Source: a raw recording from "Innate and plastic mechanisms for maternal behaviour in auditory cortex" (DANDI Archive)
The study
Mouse pups away from the nest emit ultrasonic distress calls, and virgin females can learn to retrieve them while co-housed with a mother and litter. The authors imaged excitatory or inhibitory neurons in the auditory cortex of female mice during pure tones, pup calls and calls morphed to be faster or slower, to ask how much sensitivity to calls is innate and how experience and oxytocin shape it.

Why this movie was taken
It samples a pup-naive virgin female (C57BL/6) before co-housing; the same mouse was also imaged later. In vivo two-photon calcium imaging of excitatory neurons; a cell brightens as calcium rises with firing. The indicator is not named. Pup calls morphed in tempo (changed interval between syllables) were played. The file label suggests call 61f, listed as prototypical, with values 1200, 1900 and 800 ms, probably the morphs; sound times are not stored. One grey panel, 232 frames about 0.26 s apart, 0 to 59.14 s, excerpted from raw frames 722-955 of 1220. Running mean of 3 frames (0.8 s), light smoothing, fixed contrast, gamma 0.7; no motion or bleaching correction, so shifts of the whole field may occur. Scale and orientation unknown.

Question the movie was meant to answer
Which neurons, if any, change brightness during the recording, when, and how do their changes relate to one another?

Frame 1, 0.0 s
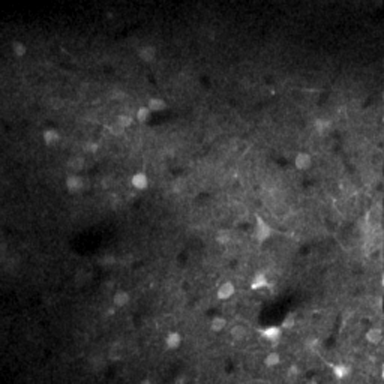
This is the auditory cortex of a living virgin mouse with no pup experience, where excitatory neurons receive sound-driven input from the thalamus and from one another. When one fires, voltage-gated channels admit calcium, the indicator binds it and the soma brightens; pumps and buffers then clear the calcium. The fading can take from about a second after a few spikes to several seconds after a burst, so brightness is a slow trace of spiking. Calls morphed in tempo probe whether these cells already prefer the natural syllable rhythm before maternal experience, though the sound times are unknown here.

At the outset, a few dozen labelled somata stand out from a dim neuropil of fine dendrites and axons. Unlabelled vessels probably account for the large dark gaps, including one bordered by two of the brightest cells. One soma above that pair has a tapering process and a side branch, consistent with a pyramidal neuron's dendrites. Some cells are moderately bright and round, while many are barely above the neuropil.

A single frame cannot separate firing from indicator level: the brightest cells may be active, strongly expressing, or unhealthy with high resting calcium. The round somata that look filled through the nucleus could reflect heavy or long expression; in other cortex, nucleus-filled cells respond less (PMC9699699). Only changes over time will identify active neurons.

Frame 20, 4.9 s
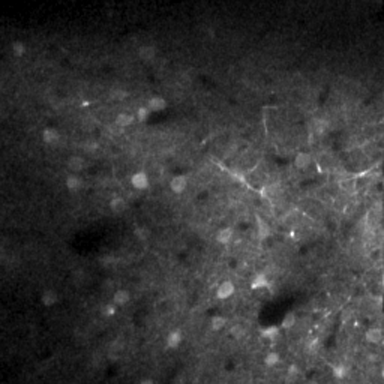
For about 3 s the population stays mostly quiet, then by 4.1 s calcium signal appears across many neurites and a few somata. A branched dendrite near the pyramidal-shaped cell goes from invisible to the strongest process in the tissue by 4.9 s. Other fine branches and bright puncta light up on the same side, and a soma beside the bright round cell emerges with another below it. Probably a shared drive reached these cells: somatic spikes propagating back into dendrites, or dendritic calcium events, could do this. A call could be the trigger, but its timing is unknown.

Not everything rises. The pyramidal-shaped soma, the cell below the vessel gap and one farther beyond it dim, which could be calcium clearing after earlier firing. However, some small vessel profiles also change shape, so a slight shift in focus could have exchanged one set of processes for another. Decay in place would support activity; a return of the original somata and vessel profiles together would favour brain movement.

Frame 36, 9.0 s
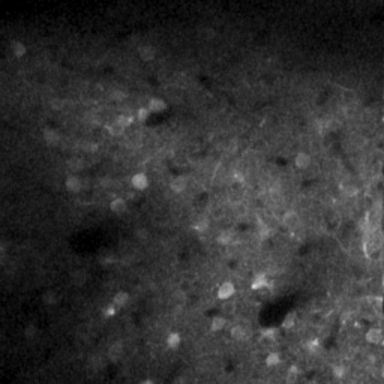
Calcium is clearing from the branched dendrite in place: it peaks near 5.4 s, has lost about half its signal by 7 s and most of it by 9 s, while the large vessel gaps and steady bright somata keep their positions. This favours activity over a focus shift for that event.

A different neuron then takes over. A pyramidal-type soma next to the pyramidal-shaped cell is almost invisible until 6 s and brightens steeply by 6.9 s, and an ascending dendrite running from it lights at the same time, as expected if spikes spread back from soma to dendrite. The dendrite fades first. Meanwhile a curved process and a thin branched one at the tissue's far side strengthen by 6.1 s. A ring-shaped soma, its nucleus darker than its cytoplasm, emerges around 7.7 s and is dimming by 9.0 s. This staggering weakens the idea of one shared drive, although the events fall close to two brief rises of the neuropil, near 5 and 7.5 s, so small groups could still share input.

Several other dendrites have no matching lit soma, so their cell bodies probably lie outside the plane; for them, back-propagating spikes and local dendritic spikes cannot be distinguished. With sound times missing, this could be call-evoked or spontaneous.

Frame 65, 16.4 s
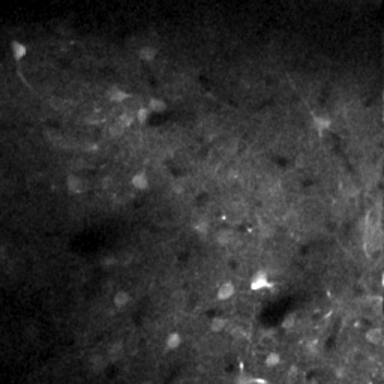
Activity now concentrates in a few strongly active neurons. A soma near the tissue's lower edge peaks at 10.2 s and loses half its extra signal within about a second. From 11 s neurites across the opposite side light up together with several somata, including a far-corner cell and its process, and the neuropil there brightens by about a quarter while that beyond the vessel does not. This local, near-synchronous group partly revives shared drive, though stimulus timing is missing.

The irregular cell beside the vessel begins to rise at about the same moment, climbs for nearly 3 s to about 14 s and then fades. Its core saturates the display and looks steady, but its rim has lost about half the rise by 16.4 s. Its round neighbour stays steady and the vessel gap keeps its place, so focus drift is unlikely. A climb that long probably means repeated bursting, not one spike.

The far-corner cell dims, then rebrightens at 15.1 s as another soma with a long thin dendrite appears. A straight process below the vessel cell lights at 10.2 and 15.1 s, along with a structure at the lower edge, but not during the irregular cell's surge, so it probably belongs to a different neuron.

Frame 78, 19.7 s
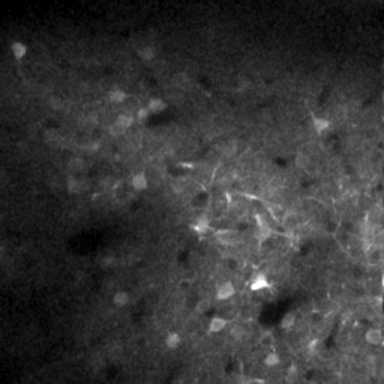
Activity passes from one small set of neurons to another while the irregular cell beside the vessel stops fading. After losing about half of its rise, it holds a plateau from 17 s to the end of this interval. Because other somata have faded smoothly over seconds, this plateau, rather than brightness itself, favours continued or renewed spiking.

Two bright puncta, probably dendrites or axons crossing the plane, clear by 17.4 s. The soma with the long dendrite then strengthens together with that process through 17.9 s, as expected if its spikes propagate back into the dendrite, and it is dimmer again by 18.7 s. By then a thick branched dendrite and several thinner ones have lit up in the central tissue, along with the pyramidal-type soma that fired near 7 s. These probably belong to several neurons sharing an input, whether a call or spontaneous cortical activity.

By 19.7 s a second branched structure appears, but some vessel profiles, the bright cell's outline and the far-corner cell's process change too. A small focus shift probably contributes here, so the structure's appearance alone is not secure evidence of firing.

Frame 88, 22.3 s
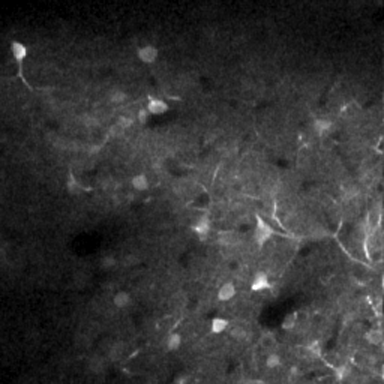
The strongest wave of activity so far passes through the central tissue. The uncertain branched structure from 19.7 s proves to include the pyramidal-shaped cell seen at the start. Its soma and dendrites and the soma below the irregular vessel cell rise in step from 19.7 s and peak by 20.7 s, with the surrounding neuropil and several dendrites brightening alongside. The large vessel gap stays put, so firing explains this better than focus shift, and the shared onset favours a common input. The lower soma's ascending dendrite lights with it, as expected if spikes spread back into the dendrites; it has nearly vanished by 21.5 s while its soma stays bright, probably because thin processes clear calcium faster.

As the pyramidal-shaped cell fades, a second, dispersed group rises from about 21.5 to 22 s: the far-corner cell with its process, a soma beside the upper vessel gap with its processes, another round soma near that edge and, at the opposite corner, the cell beyond the vessel that was bright at the start. These may share a later input, perhaps another syllable or spontaneous activity. Other fine processes also appear, where slight focus change could contribute. The irregular vessel cell stays bright.

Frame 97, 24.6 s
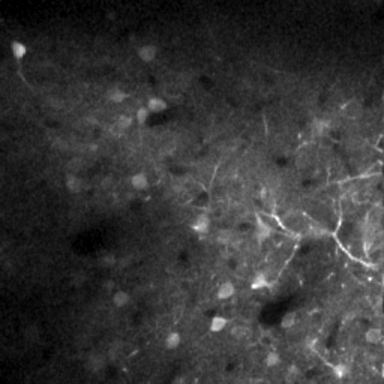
Some of the 22.3 s group clears while a large dendritic arbor fires. The soma beside the upper vessel gap loses more than half its extra signal by 23.6 s. The far-corner cell's process fades within about 1.5 s, but its soma has lost only about a fifth by 24.6 s, so calcium or indicator unbinding is slow there. The cell beyond the vessel at the opposite corner keeps rising until about 24 s with its own process lit.

Between 24.1 and 24.6 s, branches on both sides of a hazy trunk, partly lit since 20 s, brighten together with a beaded branch running toward the irregular vessel cell. They probably form one neuron's tree, with the trunk just outside the plane and the soma unidentified. The pyramidal-shaped cell has been dimming meanwhile, so some dendrites that seemed to be its own probably belong to this tree.

A thick process farther out and scattered puncta also appear, while a nearby upright process fades. Slight focus change may contribute, but the arbor brightens in place beside a stationary vessel gap. One shared input or a dendritic calcium event could explain it. The irregular cell leaves its plateau between 22 and 23.5 s and does not rise with the arbor.

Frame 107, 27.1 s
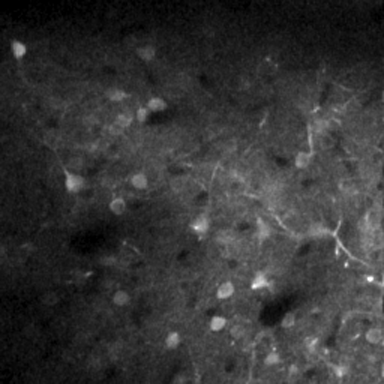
The large arbor finishes its event and firing moves to separate cells. Its thick branches peak near 25.4 s, stay strongly lit until about 25.9 s, then dim in place over the next second, while the beaded branch is nearly gone by 26.6 s. Uneven clearance fits thin branches losing calcium faster than thick ones. As the arbor peaks, the soma below the irregular cell rises a second time, to 25.1 s, so the two may share an input. The irregular cell holds its reduced level as the beaded branch disappears, so the branch probably does not belong to it.

By 26.4 s two ring-shaped somata emerge far apart, one on each side of the tissue. Their dark nuclei suggest indicator kept to the cytoplasm, as in healthy cells. A thick process leading away from one of them brightens with it and strengthens further to 27.1 s, so it is probably that cell's dendrite, although a small focus change could contribute. By 27.1 s a previously dim soma between the upper and the large vessel gaps nearly doubles in brightness and its long thin dendrite appears, good evidence of spikes spreading into that process. A shared input remains possible, but the staggered onsets favour separate firing.

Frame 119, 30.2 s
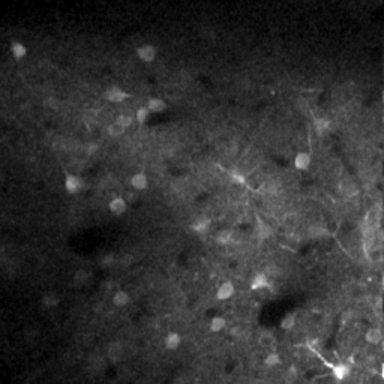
The branched dendrite that fired near 5 s fires again. Its branches and spindle-shaped hub, in the same place and shape as before, light up together by 28.2 s, peak near 29.2 s and dim in place by 30.2 s, as expected for one dendritic tree loading and clearing calcium; whether the hub is a thick dendrite or the edge of a soma is unclear. The cell beyond the vessel, at the corner opposite the far-corner cell, then brightens with its process from 29.2 s and is near its strongest at 30.2 s. That joint surge probably reflects a burst of spikes invading the dendrite, stronger than its activity at 22 to 24 s. The far-corner cell itself keeps fading.

The ring-shaped soma beside the thick process rises a second time, peaking near 28.5 to 29 s. The process, which joins it, peaks about a second earlier and fades sooner, as expected if this is one neuron whose dendrite clears calcium faster than its soma. The other ring-shaped soma also peaks near 29 s, its dark nucleus filling in, and several distant somata sharpen as fine dendrites vanish, so slight focus change may contribute. Several cells peak between 28 and 29 s, so small groups sharing input are as likely as strict sequential activation.

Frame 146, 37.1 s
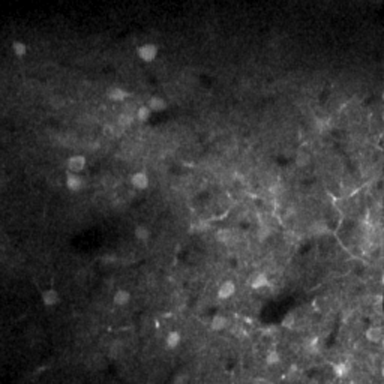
The cell beyond the vessel ends its burst and activity passes through several scattered neurons. Its process stays lit to 31.2 s and has largely faded by 33.8 s, while the soma clears more slowly. The two ring-shaped somata that peaked near 29 s also dim over several seconds, as expected when firing slackens and calcium is cleared.

From 31.5 to 32.5 s a large round soma near the far edge brightens sharply. Over the next second a compact tangle of fine neurites near the vessel-bordering pair lights up and then fades in place, as the large gaps and nearby somata persist. It is probably one neuron's dendrites, perhaps of a soma at its margin that is bright to about 35 s, or of one out of plane; axons are possible. A small soma with thin processes appears by 33.8 s; the processes fade first.

A central dendrite and a lower neurite pair are lit at 31.2 to 32.5 s, largely silent in between, and lit again at 37.1 s. That suggests repeated shared input, although returning focus could also contribute. By 37.1 s a long branched dendrite strengthens and a ring-shaped soma, the upper of a close pair, begins to brighten. The irregular vessel cell has slowly settled back to its earlier resting level.

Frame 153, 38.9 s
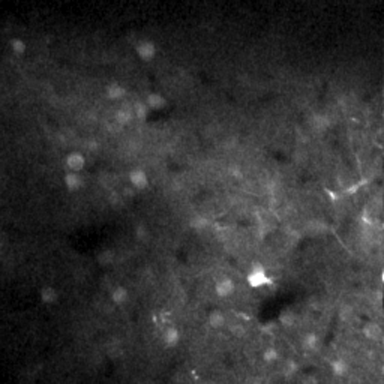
Two neurons fire in turn. The ring-shaped upper soma of the close pair roughly doubles in brightness between 36.9 and 37.6 s, nucleus still dark, and then dims. The irregular cell beside the vessel then begins a second strong burst, about 26 s after its first. It starts rising by 37.9 s and is intensely bright from 38.4 s, while its round neighbour dims slightly. The rise starts before the tissue moves, and that contrast, after its intervening decline, points to renewed spiking and calcium entry rather than unhealthy, permanently high calcium. Sound times are missing, so a call cannot be separated from spontaneous activity.

The branched dendrite behaves unevenly: its V-shaped upper part strengthens to 38.4 s as its lower branches fade. Local dendritic calcium could do this, but so could tilting or a slight shift of the imaging plane, because the tissue begins to slide from about 38.5 s, somata blur, and many fine dendrites across the central tissue disappear together. Their loss is therefore weak evidence of falling activity. Two puncta near the vessel gap peak around 37.6 s and then fade, before the burst is fully developed, so they probably belong to other neurites.

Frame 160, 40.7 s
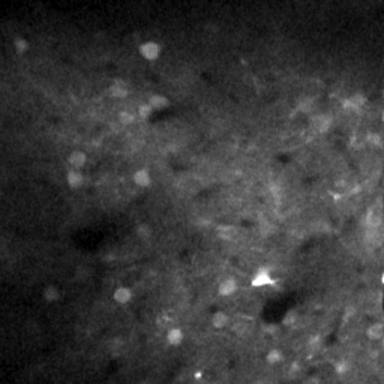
The cortex moves during this interval, so most of the changes cannot be read as firing. The tissue slides from 38.5 s, is displaced most at 39.4 s, by about half a soma's width, and settles only partly by 40.2 s, when the somata sharpen in displaced positions. Breathing, grooming or a body movement could cause this; a startle to sound is possible but untestable here. The neuropil is dimmest near 39.7 s and then brightens across most of the field by about a fifth to 40.7 s. That could be renewed activity accompanying the movement, or a different plane.

The irregular vessel cell stays very bright throughout, consistent with its burst continuing, but its blocky outline becomes triangular. A different slice of the cell is probably being sampled, so the size of its burst is uncertain.

One round soma well away from the vessel cell, steady until now, begins to brighten at 40.2 s and climbs at each frame to 40.7 s, faster than its surroundings. It is the best candidate for new firing. The V-shaped dendrite is still strong at 39.4 s, weakens across the movement and keeps fading to 40.7 s; calcium clearance and defocus probably both contribute. Patchy neurites beyond it brighten at 40.5 to 40.7 s, perhaps as part of the same field-wide rise.

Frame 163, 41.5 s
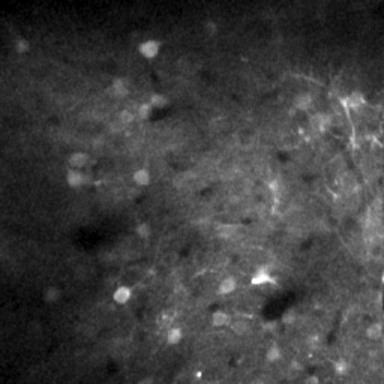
The neuropil is brightening through most of the tissue, reaching about a third above its level during the movement, and one neuron stands out as firing. The round soma on the near side of the tissue, well away from the vessel cell, continues the climb it began at 40.2 s, more than doubling in brightness by 41.5 s, far more than its surroundings, and a thin process leading away from it becomes visible. Calcium entry with spikes spreading into that process is likelier than focus alone. Several other round somata rise more modestly with the neuropil.

The field-wide rise is uneven, weakest beyond the vessel and strongest toward the far side, and the tissue is still displaced and drifting. Widespread synaptic and dendritic activity after a movement could cause it, but a tilted or shifted plane cannot be excluded.

The patchy neurites at the far side resolve into a branched dendrite: two lit patches are joined by a continuous shaft at 41.5 s, while a separate beaded vertical process strengthens in the central tissue. Fine processes, a faint ring-shaped soma and crisper vessel profiles also appear, so refocusing and activity probably both contribute. The V-shaped dendrite loses its longer arm, as expected from continued clearance or defocus. The irregular vessel cell remains very bright.

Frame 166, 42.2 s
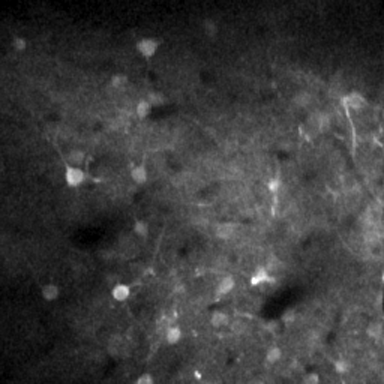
The field-wide rise peaks near 41.7 s and begins to subside while one neuron starts firing. The lower soma of a close pair, across the large vessel gap from the round soma, brightens at every step from 41.5 to 42.2 s, continuing upward as the neuropil falls. By 42.0 s a thin process leaves its upper edge, with a hooked neurite and short bright segment on its other side. Its partner dims slightly, so calcium entry with spikes spreading into the process is likely; this soma and thin dendrite were also active near 27 s. The tissue is still displaced, a faint distant soma sharpens and neighbouring cells gain fine processes, so refocusing may add to the rise.

The round soma has stopped brightening near its peak, and its process weakens at 41.7 s before returning, too quickly for calcium alone, so that process is weak evidence about firing. The central vertical process concentrates into a bright swelling on a shaft, while the far-side dendrite loses its side branches. The irregular vessel cell is now dimmer and looks smaller, through clearance or a different slice.

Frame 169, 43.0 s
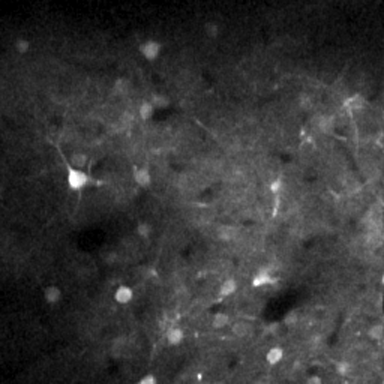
The lower soma of the close pair continues its calcium rise, a strong burst. It brightens from 42.2 to 43.0 s while its partner stays dim and the neuropil falls back, and its ascending process thickens. By 42.8 s a second process is visible descending toward the large vessel gap. Together these suggest a pyramidal-type neuron whose spikes spread into several dendrites, although a better-centred plane may add to the brightness.

Beyond the vessel beside the irregular cell, the lower-edge soma that fired at 10.2 s fires again: from 42.5 to 43.0 s it rises by nearly half while nearby somata do not. It had stayed steady through the movement itself, which makes refocusing an unlikely cause.

The tissue steps again at about 42.4 s: the round soma loses its thin processes by 42.8 s yet stays bright, so that loss could be defocus as well as faster clearance in thin branches. The far-side dendrite's shaft fades progressively, probably through clearance. The irregular vessel cell is still bright but well below its peak. The two rising somata could share an input, but nothing here links them to a call.

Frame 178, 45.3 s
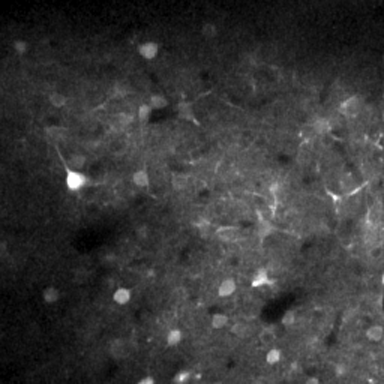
Activity returns to the V-shaped dendrite that faded after the movement: both arms brighten in place by 43.5 s, peak around 44.0 to 44.5 s and dim only slightly by 45.3 s. Its branch point stays put, so renewed calcium entry is likelier than refocusing. Branched neurites beyond the upper vessel gap also light up from 43.5 s, and a hazy soma becomes visible among them later.

A second group follows as the central vertical process fades. From 44.5 to 45.1 s the pyramidal-shaped cell, which fired at 20 s and had since faded from view, re-emerges with its radiating dendrites just beyond that process, with a curved neurite nearby. Weak firing could do this, but a nearby profile turns into a ring and other fine processes are exchanged, so the tissue settling back toward its earlier plane probably contributes.

The close pair's lower soma stays very bright while its side and descending processes vanish, through faster clearance or defocus. The lower-edge soma peaks near 43.5 s, then dims. The irregular cell has lost most of its second rise 7 s after it began, though it remains above its resting level.

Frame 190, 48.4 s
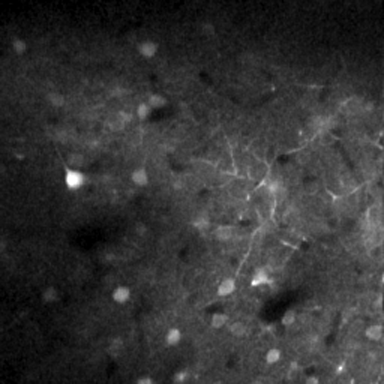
The central tissue quietens, and the plane briefly shifts to reveal a large branched dendritic tree. The V-shaped dendrite gradually dims, while the pyramidal-shaped cell and its neighbours weaken by 46.9 s. From 47.9 s an oblique trunk appears, along with central branches and a long process running past a small vessel. By 48.4 s the branches are sharp across the central tissue.

The tissue slides slightly at the same time, from 47.4 s to a maximum at 48.1 s, and starts to return by 48.4 s. A tree that appears all at once with that movement may have been carried into the plane already filled with calcium, so its appearance alone is weak evidence of firing; a real event at that moment is still possible.

The trunk reaches the round neighbour of the irregular vessel cell, making it a candidate source, with an apical dendrite in the right direction. However, that soma barely brightens, so a different neuron's dendrite passing close by is also possible. The trunk crosses the place of the pyramidal-shaped cell, which has no visible soma in this plane. The close pair's lower soma stays bright as its ascending process fades, consistent with faster clearance there; the irregular cell dims somewhat.

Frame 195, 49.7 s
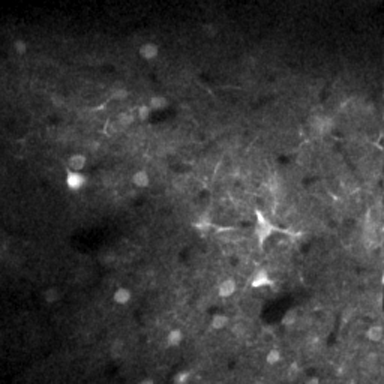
A group of neurons fires together. The large tree fades from 48.6 s and is almost gone by 49.2 s as the tissue slides back, so defocus probably removes it as much as clearance. From 49.2 s the pyramidal-shaped cell lies in its place and brightens steeply to 49.7 s with its tapering dendrites, far faster than it re-emerged earlier. The neighbouring pyramidal-type soma, with a process pointing toward it, rises alongside.

Within the same half second the irregular vessel cell rises a third time, less strongly than before, and the close pair's upper soma brightens by nearly half and again shows its dark nucleus, as when it fired at 37.6 s. The neuropil of the central tissue brightens too, while the round neighbour of the irregular cell stays steady or dims slightly. So many cells rising at once while others do not is better explained by shared input than by focus, although a small remaining shift may contribute. Whether that input was a call cannot be told.

Earlier, neurites near the upper vessel gap light by 48.9 s and dim by 49.7 s.

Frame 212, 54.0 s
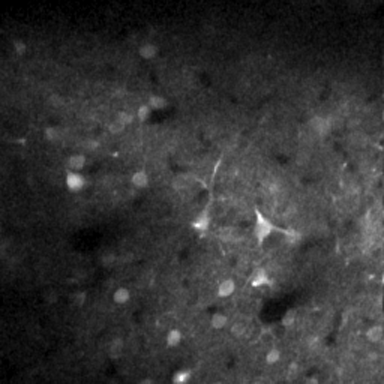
The pyramidal-shaped cell fires twice while its neighbour comes up more slowly. The first peak is at 50.4 s; it falls until 51.5 s, rises to an equal second peak at 52.5 s and then declines to 54.0 s. Its tapering outline persists throughout, which supports a soma with dendrites in a stable plane.

The neighbour holds a moderate signal until 51.7 s. From then its soma climbs, and by 52.5 s its long ascending dendrite, the one lit near 7 and 22 s, brightens with it, joined by a side branch at 53.3 s, as expected when spikes invade an apical dendrite. The first cell's second peak and the neighbour's rise start together, so a shared input is plausible. The process that pointed from the neighbour toward the first cell fades instead, so it may belong to another neuron.

Fine neurites around both cells light up at 52.5 to 53.3 s and largely vanish by 54.0 s, with a brief rise in neuropil. Shared input could explain this; the tissue is now fairly still, but changing processes elsewhere suggest that focus contributes a little. The close pair's lower soma and the irregular vessel cell dim gradually, consistent with slackening bursts, while the lower-edge structure brightens.

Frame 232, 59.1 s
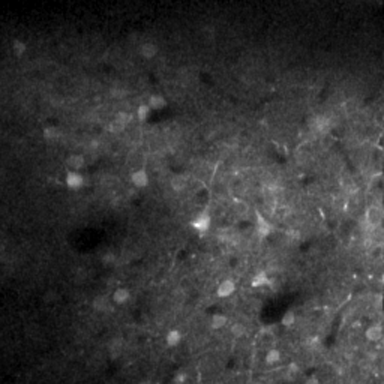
The pyramidal-shaped cell's firing winds down while its neighbour stays active. Its soma and side process dim from 54.8 s, and by 59.1 s the process is barely visible, as expected when calcium is cleared after firing slackens. The neighbour keeps its soma as bright as at any time to the end, rising slightly again near 57 to 58 s, while its ascending dendrite gradually fades, so the pair do not simply follow one drive. The lower-edge structure also loses most of its signal.

Beyond the vessel, many short neurites and puncta light up together by 55.8 s, stay bright to 56.6 s and largely fade by 58.4 s, while nearby round somata barely change and the tissue hardly moves. These are probably dendrites or axons crossing the plane, sharing an input. A different set, including a process along a small vessel, is lit at 59.1 s, but a ring-shaped soma and darker vessel profiles appear too, so refocusing probably contributes.

The recording ends without sound times: activity came in staggered groups, with a few long bursts, but none can be tied to a call.

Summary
Excitatory neurons in auditory cortex integrate sound-driven and local input; spiking admits calcium, which is then cleared. Here activity came in irregular waves of small, changing groups, mostly 1.3 to 4 s apart, each with a slight rise of the neuropil (clearest near 5, 11, 20, 25, 28, 37, 50 and 52.5 s). One branched dendrite fired near 5 and 29 s. The irregular vessel cell rose at 11.2 s, peaked near 14 s, held a lower plateau to 22 s, returned to rest by 35 s, and rose again at 37.9 and, more weakly, 49.4 s. The pyramidal-shaped cell fired at 20 s, 50 s and 52.5 s. A large arbor fired at 24 to 26 s. The brain moved at 38.5 to 40 s; the neuropil then brightened by about a third to 41.7 s, and the round soma (from 40.2 s) and the close pair's lower soma (from 41.5 s) fired.

Two cells at opposite corners must be kept apart: the far-corner cell beyond the upper vessel gap rose at 11, 15 and 22 s and then only faded, while the cell beyond the large vessel near the irregular cell faded from the start, rose at 22 to 24 s and peaked near 31 s.

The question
Partly answered. Individual neurons clearly changed, and their changes were related: several somata, dendrites and neuropil rose together at 11, 20, 22, 24 to 25 and 49.5 s, but membership changed from wave to wave and many round somata changed little. Somata faded with time constants from about 1.5 to over 10 s, dendrites usually faster, so long brightness alone does not prove continued firing. The waves showed no reliable rhythm, and similar irregular waves occur in other recordings. In rodent auditory cortex, responses ride on brief network events that also arise spontaneously (PMC4168681), so without sound times nothing shows call responses or tempo preference. Movement makes many fine-process changes after 38.5 s uncertain, notably the field-wide brightening at 41.7 s and the tree at 48.4 s, which came and went with a brief slide of the tissue.

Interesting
1. The irregular vessel cell climbed for nearly 3 s, partly decayed and then held a plateau for about 5 s. The plateau favours continued spiking; slow calcium handling could explain the later tail. Its return to rest, and a burst from a still lower level in another baseline recording of this field, argue against a permanently overloaded cell. I am confident it rose, less so of the sizes, since its core saturates and its outline changed. Targeted electrical recording during imaging would test this.

2. Dendrites often lit without a visible active soma. In visual cortex, nearly all apical-tuft events are also seen in the soma and branch-specific ones are rare (PMC6974354), so out-of-plane somata are the likelier source here too, and the V-shaped dendrite's uneven change (37.1 to 38.4 s) may be tilt. Confidence is low. Fast volumetric imaging with a calcium-independent structural marker would test this.

3. Groups of cells rose within about half a second of each other, for example four somata at 49.2 to 49.9 s. They may share thalamic or local input. Confidence is moderate for coactivity, low for cause. Aligning repeats to sound and movement records would separate call responses from spontaneous and movement-related waves.

